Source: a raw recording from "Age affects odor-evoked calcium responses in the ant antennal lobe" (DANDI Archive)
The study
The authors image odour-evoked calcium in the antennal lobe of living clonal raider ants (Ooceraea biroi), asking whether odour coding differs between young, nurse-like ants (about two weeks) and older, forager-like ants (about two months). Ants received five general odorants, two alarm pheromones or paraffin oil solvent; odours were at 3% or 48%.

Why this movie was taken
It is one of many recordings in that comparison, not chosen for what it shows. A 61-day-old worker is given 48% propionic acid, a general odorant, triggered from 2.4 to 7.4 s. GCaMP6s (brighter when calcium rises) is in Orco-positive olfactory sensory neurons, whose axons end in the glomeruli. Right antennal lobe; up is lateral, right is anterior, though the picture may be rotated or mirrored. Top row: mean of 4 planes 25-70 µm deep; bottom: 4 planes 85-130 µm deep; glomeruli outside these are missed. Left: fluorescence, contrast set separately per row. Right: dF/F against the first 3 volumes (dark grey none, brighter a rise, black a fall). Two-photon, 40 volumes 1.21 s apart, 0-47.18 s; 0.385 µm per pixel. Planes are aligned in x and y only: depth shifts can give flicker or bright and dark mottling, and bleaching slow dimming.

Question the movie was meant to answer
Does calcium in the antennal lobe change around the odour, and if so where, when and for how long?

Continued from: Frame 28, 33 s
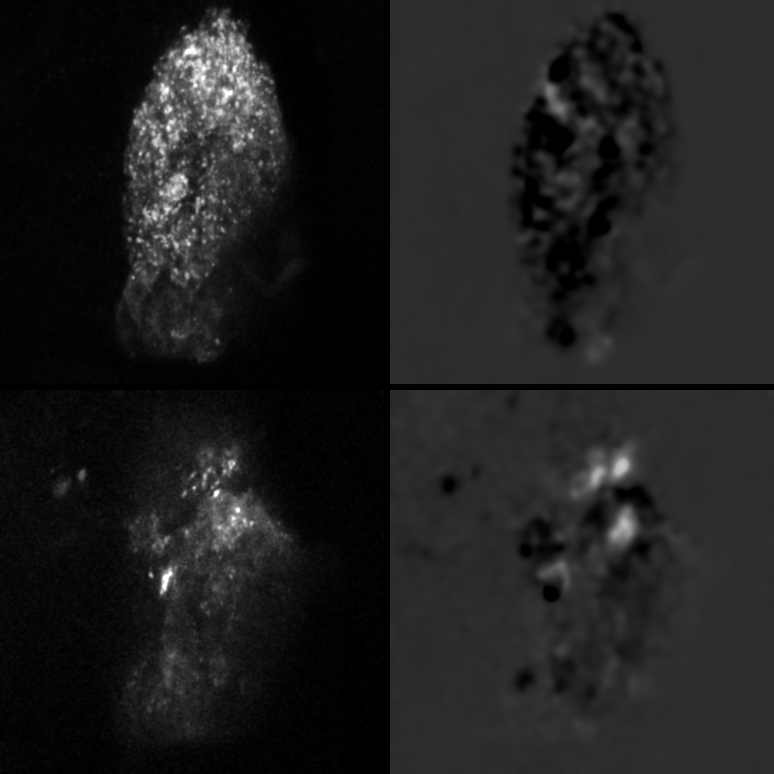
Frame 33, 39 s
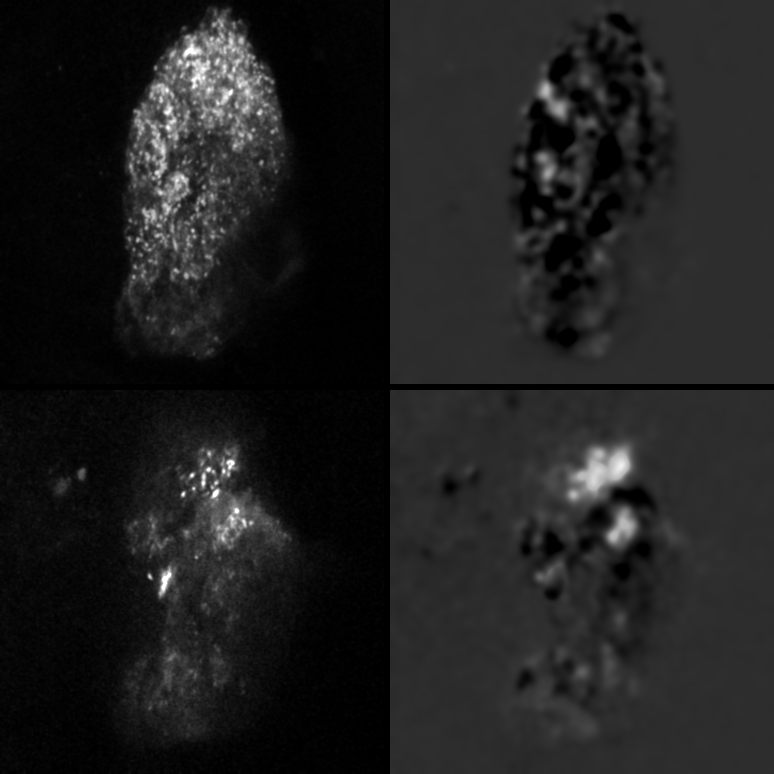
The ant's brain is still shifting in depth, and no sensory terminals give a convincing new calcium response about 32 s after the odour ended. The deep lateral cluster flares at 34 s, subsides at 35 and 36 s, begins to rise at 38 s and flares more strongly at 39 s, when many more of its terminals stand out in raw fluorescence. The glomerulus-sized patch rises with it at 34 and 39 s.

At 39 s the superficial tissue changes in the same volume. The mid-lobe clump becomes less distinct, an oval granular outline sharpens near the posterior edge, and a compact rise appears there between dark partners. Another compact rise, toward the anterior edge, builds to about 18% from 35 to 38 s and dims at 39 s. Such linked changes fit whole-tissue displacement better than receptor firing, though spontaneous activity remains possible.

The patch splits into two lobes at 39 s as its neuropil changes texture. It stays raised throughout, far longer than GCaMP6s would take to fade after brief firing. A lasting depth offset from baseline therefore seems likelier than sustained propionic acid input.

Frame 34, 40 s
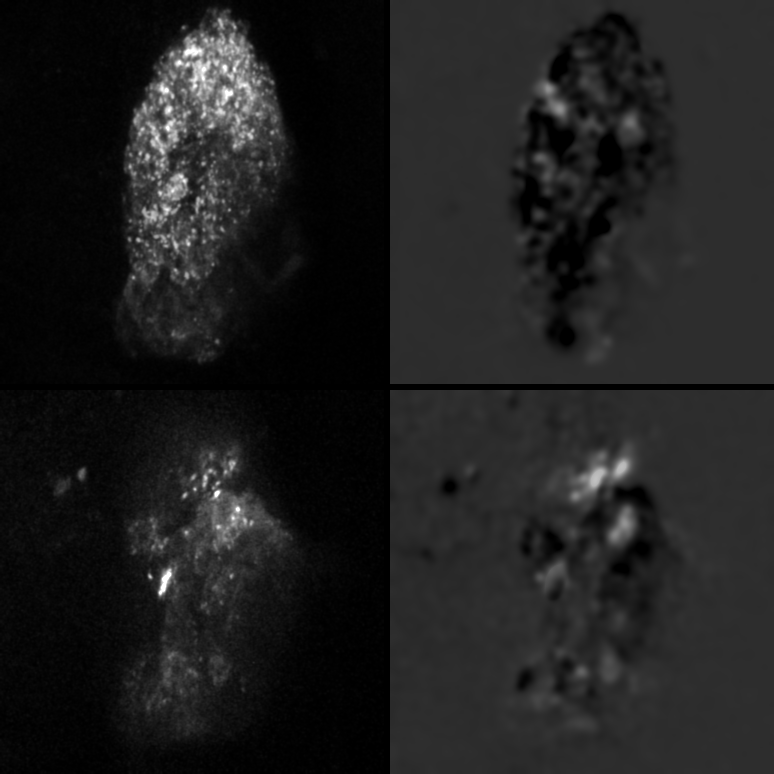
The brain has probably slid partway back from its 39 s position, and the sensory terminals show no convincing new odour input about 33 s after propionic acid ended. The deep lateral cluster's broad flare shrinks within one volume to two narrow spots with a faint trail, and fewer of its terminals stand out in raw fluorescence. The glomerulus-sized patch dims and narrows in step, but both stay above baseline and the dark band between them remains. In the superficial planes, the posterior oval outline softens, the mid-lobe clump becomes distinct again and the medial tissue darkens.

These joint reversals support the 39 s reading of displacement, and the cluster's loss is quick for GCaMP6s clearance alone, although a spontaneous burst ending there cannot be excluded. The compact superficial rise toward the anterior edge, dimmed at 39 s, is back and stronger than at 38 s, at about 25%. A few terminals could be firing spontaneously, but it dipped and returned with the displacement and sits beside dark tissue, so movement is likelier.

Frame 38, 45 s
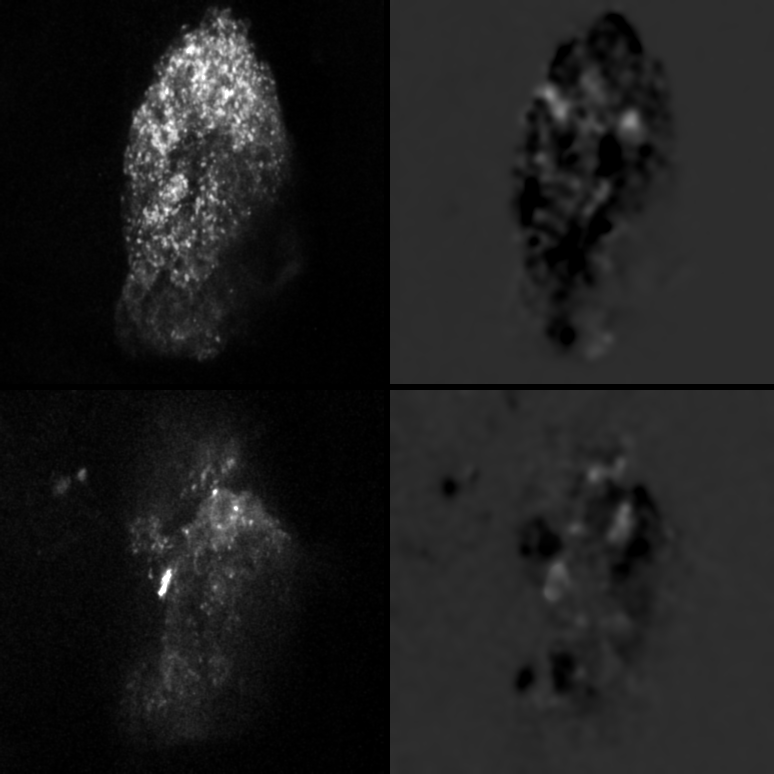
The brain has probably moved through one more depth excursion, and the sensory terminals show no convincing new odour input about 37 s after propionic acid ended. The deep lateral cluster holds at 41 s, flares at 42 and 44 s, then falls to two faint spots by 45 s as most of its separate terminals fade from the raw fluorescence. The dark spot posterior to the lobe nearly disappears at 42 s and returns afterward, so tissue outside the lobe takes part. At 45 s the glomerulus-sized patch dims and narrows and the deep medial end darkens, too fast and widespread for GCaMP6s clearance alone.

The compact superficial rise toward the anterior edge holds near 27% at 41 and 42 s and climbs to about 40% by 45 s. It does not follow the cluster's swings in these volumes, so spontaneous firing in one glomerulus is possible. Its slow climb and the dark tissue beside it also fit gradual drift, and its late timing makes an odour response unlikely.

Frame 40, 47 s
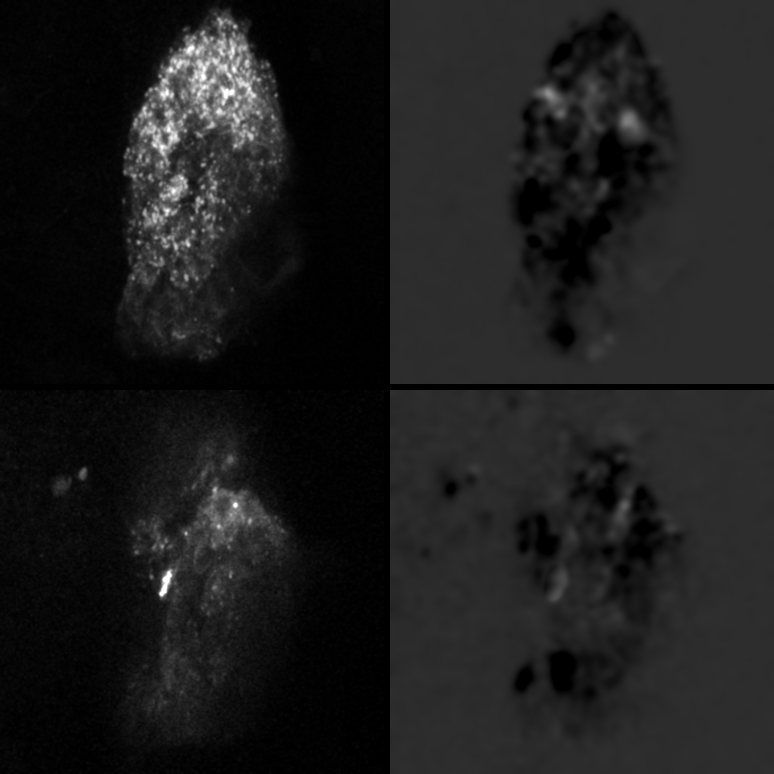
The brain has probably slid further in the direction it was moving at 45 s, back toward its depth in the early volumes, and the sensory terminals end the recording, about 40 s after propionic acid ended, without convincing new input. The deep lateral cluster falls from two faint spots to well below baseline over 46 and 47 s as its separate terminals blur out of the raw fluorescence, much as they did at 1 s. The glomerulus-sized patch shrinks to a thin streak in the same volumes, as expected if displacement had produced most of its rise, and the dark areas around it and at the deep medial end spread. The compact superficial rise toward the anterior edge persists near 36%, so spontaneous firing or a lasting depth offset remains possible there.

Overall, this worker shows one probable odour response, small and local. The soft superficial rise between mid-lobe and the anterior edge began during the odour, peaked as it ended and faded within about 6 s, without the paired gain and loss of the other changes. One trial does not confirm it. Weak input, unsampled glomeruli or Orco-negative acid-sensing neurons could also have responded unseen.

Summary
In this 61-day-old ant, GCaMP6s reports calcium in Orco-positive sensory axon terminals, the input to antennal lobe glomeruli. At rest (0 s), fine granular terminals pack the superficial planes, while the deep neuropil is sparser with a few very bright spots. Propionic acid was triggered from 2.4 to 7.4 s. A soft superficial rise between mid-lobe and the anterior edge, about 18 by 14 µm, appeared at 6 s, peaked near 18% at 7 s, fell to about 8% by 10 to 11 s and was back at baseline by 13 s.

Stronger changes came later in deep tissue. A glomerulus-sized patch grew from 7 s, then from 13 s rose and fell in step with the deep lateral cluster, and had shrunk to a streak by 47 s. The cluster was already unstable at 1 s. It flared at 17, 19, 23, 27, 34, 39 and 42 to 44 s as separate terminals came into view, then fell below baseline. Changing outlines, paired gains and losses, and simultaneous shifts elsewhere suggest the brain moved in depth, although some calcium signal may be hidden beneath.

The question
Probably yes, but only in one small place. The superficial rise between mid-lobe and the anterior edge begins about 3.6 s after the trigger, peaks as the odour ends and is gone about 6 s later. It keeps most of its resting texture, and no other superficial rise of that size appears so sharply in the recording. In the same ant, ethanol raised one different superficial glomerulus, also peaking at 7 s, so this is what a response can look like here, and ethanol did not raise the propionic acid site. A repeat propionic acid trial showed at most a weak rise there (about 4%), so the response is not confirmed.

The deep patch is stronger, but it grows long after odour offset, follows the cluster volume by volume (17 to 23 s) and is lost as the brain slides back (45 to 47 s), so it is mostly movement. The lateral cluster moved before the odour (1 s) and also flared late in the ethanol trial. No broad activation appeared. Weak input, unsampled glomeruli or Orco-negative acid sensing cannot be excluded, and one trial says nothing about age.

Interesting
1. The brain shifts repeatedly, for example between 22 and 27 s and at 39 to 40 s. Muscle, gut or circulatory movement could cause this. I am fairly confident of the motion, but not of its source or any link to odour, since it began before the trigger. Filming the body, faster imaging with a calcium-insensitive marker and solvent trials would test this.

2. The deep lateral cluster has coarse, separate bright terminals, unlike the finer superficial texture. It could be a distinct sensory subset or passing axon bundles. The difference is clear, its meaning uncertain. Synaptic staining and tracing axons to their sensilla would separate these.

3. A compact superficial rise toward the anterior edge builds from 35 s, dips at 39 s, then climbs to about 40% by 45 s and persists to the end. It could be spontaneous input to one glomerulus, but slow drift is as likely because dark tissue adjoins it; my confidence is low. Longer odour-free recordings with depth correction, repeated after silencing the antenna, would test it.

